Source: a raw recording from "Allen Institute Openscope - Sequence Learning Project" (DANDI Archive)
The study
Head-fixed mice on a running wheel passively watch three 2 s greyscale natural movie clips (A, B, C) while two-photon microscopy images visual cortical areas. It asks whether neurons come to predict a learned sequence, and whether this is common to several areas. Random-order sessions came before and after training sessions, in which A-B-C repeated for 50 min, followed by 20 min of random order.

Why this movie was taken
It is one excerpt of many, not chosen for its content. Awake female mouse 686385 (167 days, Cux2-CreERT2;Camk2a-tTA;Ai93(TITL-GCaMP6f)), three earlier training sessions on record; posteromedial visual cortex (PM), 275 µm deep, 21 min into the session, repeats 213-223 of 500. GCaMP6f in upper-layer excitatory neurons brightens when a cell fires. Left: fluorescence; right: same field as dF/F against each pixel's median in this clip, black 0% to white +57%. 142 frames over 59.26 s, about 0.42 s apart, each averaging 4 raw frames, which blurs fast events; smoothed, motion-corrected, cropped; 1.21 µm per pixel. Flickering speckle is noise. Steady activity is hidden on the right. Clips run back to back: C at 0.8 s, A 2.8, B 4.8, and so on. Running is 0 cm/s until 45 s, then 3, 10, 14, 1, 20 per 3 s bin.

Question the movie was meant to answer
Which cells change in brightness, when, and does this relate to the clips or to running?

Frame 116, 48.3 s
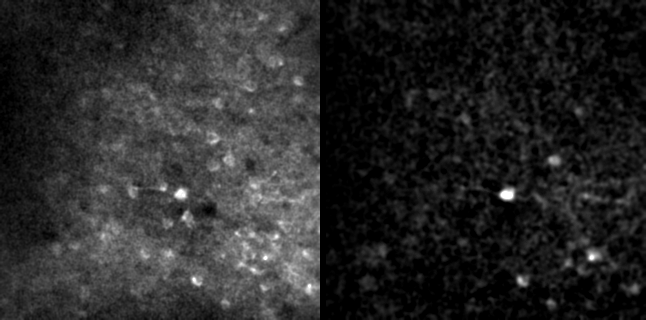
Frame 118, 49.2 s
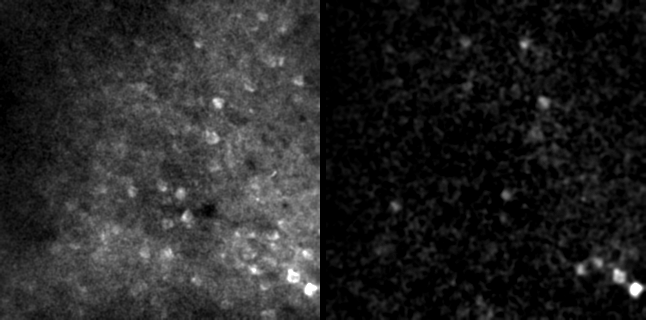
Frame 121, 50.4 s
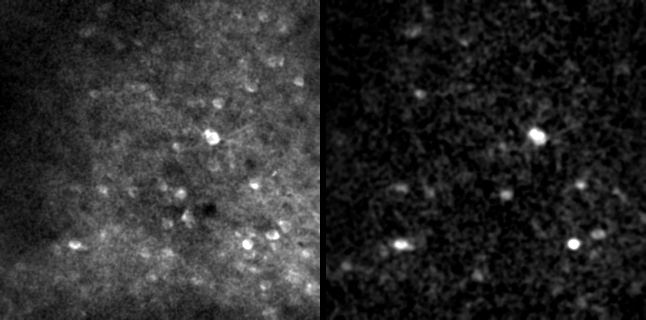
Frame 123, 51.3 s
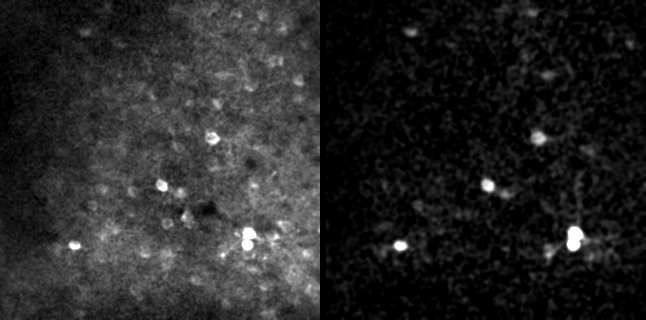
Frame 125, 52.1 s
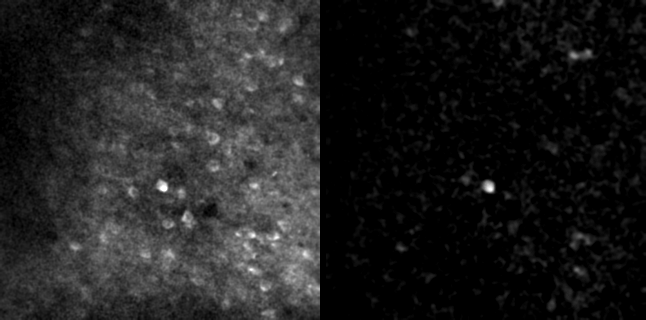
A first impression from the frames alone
A nearly silent neuron becomes repeatedly active only after movement begins, whatever the clip. Seen in sampled frames: this soma shows at most a faint rise during stillness (18.1 s). It is then up at 48.3 and 48.8 s, faintly at 49.2 s, up at 50.4 s, faintly at 51.3 s, moderately at 53.8 s and strongly at 57.2 s. These fall in B, C and A, so the recruitment looks gated by state rather than by one clip phase. The notes treat its flares separately and do not draw out the contrast with 48 s of near-silence. Inference: a running- or arousal-gated cell, perhaps disinhibited, lying beside a neuron that is active in both states. The flare at 38.2 s near the vessel appears to be a different, adjacent soma, which needs checking.

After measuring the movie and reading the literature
Quiet film-tuned neuron flares once mouse moves
One mouse visual-cortex neuron that barely responded for 45 seconds flared repeatedly once the animal moved, mostly at the same moments of the repeating film clips as in an excerpt from three days earlier, where it also flared strongly with the mouse sitting still.

Two tests decide this finding. Whether the cell responds at other movement onsets in the session cannot be run on a one-minute excerpt. Whether the gating appears in another session came out against it: in rec_16015152, three days earlier, the matching soma exceeded 0.3 in 2 of 22 still passes of its preferred clip moments and 1 of 7 moving passes (p = 0.58), and flared to +0.83 and +0.41 with the wheel at rest.

What is seen in this movie is solid. The soma is separate from the central neuron and from the neighbour that caused the 20.2 and 38.2 s flares. Over 45 s of stillness it gave one transient of +0.16. After movement began it peaked at +0.58, +0.55, +0.39 and +0.58 (p = 0.014). Preferred moments gave responses above 0.3 in 0 of 22 still and 4 of 7 moving passes, using windows chosen after the fact. Lateral shifts stay within 0.25 px and resting images correlate at 0.995. Frame averaging blurs timing but cannot create the rise; excerpting can make one coincidence look like a rule.

"Whatever the clip" is not supported. Flares fall at B+1.4, C+1.0 to 1.1 and A+0.3 s. In the earlier session they fall at B+1.2 to 1.4, C+0.9 to 1.2 and A+0.2 s, with one weak exception in each session. The whole phase profile correlates at 0.86, p 0.0004 to 0.010 over 27 variants, and 53 position-matched cells average 0.44 against 0.02 for mismatched pairs. But event matching is fragile: 5 of 6 events match within 0.2 s (p = 0.02), losing significance at 0.3 s (0.09). Removing central-cell-active frames lowers r to 0.49-0.73. The random-order excerpt, in a different plane, gives only weak signals.

The best account, at about 50%, is one sparse, cycle-tuned excitatory neuron whose responsiveness rose in one movement episode. The field's event rate also rose about threefold, and 18 of 131 spots were recruited. But of the 9 recruited spots active in the earlier session only this one kept its phase profile, so I make no claim about a class. Gain, arousal and disinhibition are untested. Plain coincidence of a sparse cell with movement remains at about 27%.

No paper from this dataset was found. The nearest, PMC8967903, already shows PM cells tuned up and down by running, and PMC8397750 shows fixed movie episodes with unstable gain. What is left is a single, unreplicated example linking the two.

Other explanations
1. Chance or session-to-session variability of a sparse, cycle-tuned cell that happened to coincide with movement. For: one bout; p = 0.014 for a cell picked from 131; no gating in rec_16015152. Against: field-wide rise at the same time; 0 of 22 versus 4 of 7 passes. About 27%.
2. State-gated cell indifferent to the clip (first reader). For: near-silence then repeated flares; loose windows make the phase match non-significant. Against: whole-profile match across days and strong still-period flares earlier. About 15%.
3. Focus shift, drift or neuropil spill. For: flares at 18.1, 57.2 and (rec_16015152) 54.2 s coincide with the central cell. Against: shifts 0.25 px or less, resting images correlate 0.995, separate footprint, and f116, f120, f134 occur without strong central-cell activity. An axial shift cannot be fully excluded without a z-stack. About 3%.
4. Two different cells matched between days. Footprint correlation 0.88-0.89 at the strongest flare but 0.56-0.76 at weaker ones; population control argues against. About 5%.
5. VIP disinhibition: a mechanism, not an alternative; no interneurons imaged, not testable.

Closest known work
Nearest: PMC8967903 (opened, passages). Allen calcium data in six visual areas including PM; all regions had many cells tuned positively and negatively to running, net correlation often negative in PM, responses more reliable when running. Same: area, running-related excitatory cells. Differs: population statistics and standard stimuli; here the field's activity rises.
PMC8397750 (opened, passages): V1 neurons give episodes at fixed times of a repeated natural movie, stable in time, unstable in gain over weeks; whether behaviour contributes is said to be unclear. Differs: V1, no running switch.
PMC13082715 (opened, passages): locomotion modulates gain and can alter tuning components selectively. Differs: orientation/speed tuning curves.
PMC5030095 (opened, passages): 47% of V1 excitatory neurons locomotion-responsive during visual stimulation; challenges SST disinhibition. Differs: V1, visual stimulation and darkness.
Left as new: only one PM cell in which fixed moments of a trained clip cycle go from near-absent to strong within a minute, unreplicated.

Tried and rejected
- Drift, lateral shift and baseline change: none found.
- Adjacent soma as source of the 20.2 and 38.2 s flares: a different cell.
- Strict running gate: rejected by still-period flares in rec_16015152.
- Clip-independent firing: disfavoured by whole-profile match, not excluded by event matching with wide windows.
- Generalising tuned gain to the other recruited cells: failed, 1 of 9.
- Uniqueness: rejected, 17 other spots meet the loose criterion. That count (18) is the maximum of the circular-window null (median 2, 95th percentile 16).
- Spill from the central cell: excluding its active frames weakens but does not abolish the match.
- Processing: averaging 4 raw frames merges brief events and blurs timing by about 0.4 s; smoothing could mix close neighbours; median dF/F would hide steady activity but I used the left panel with gamma undone, and the resting image is unchanged. None makes a rise confined to the end. The one-minute excerpt, however, can make a rare coincidence look like gating; the other 49 min cannot be read here.

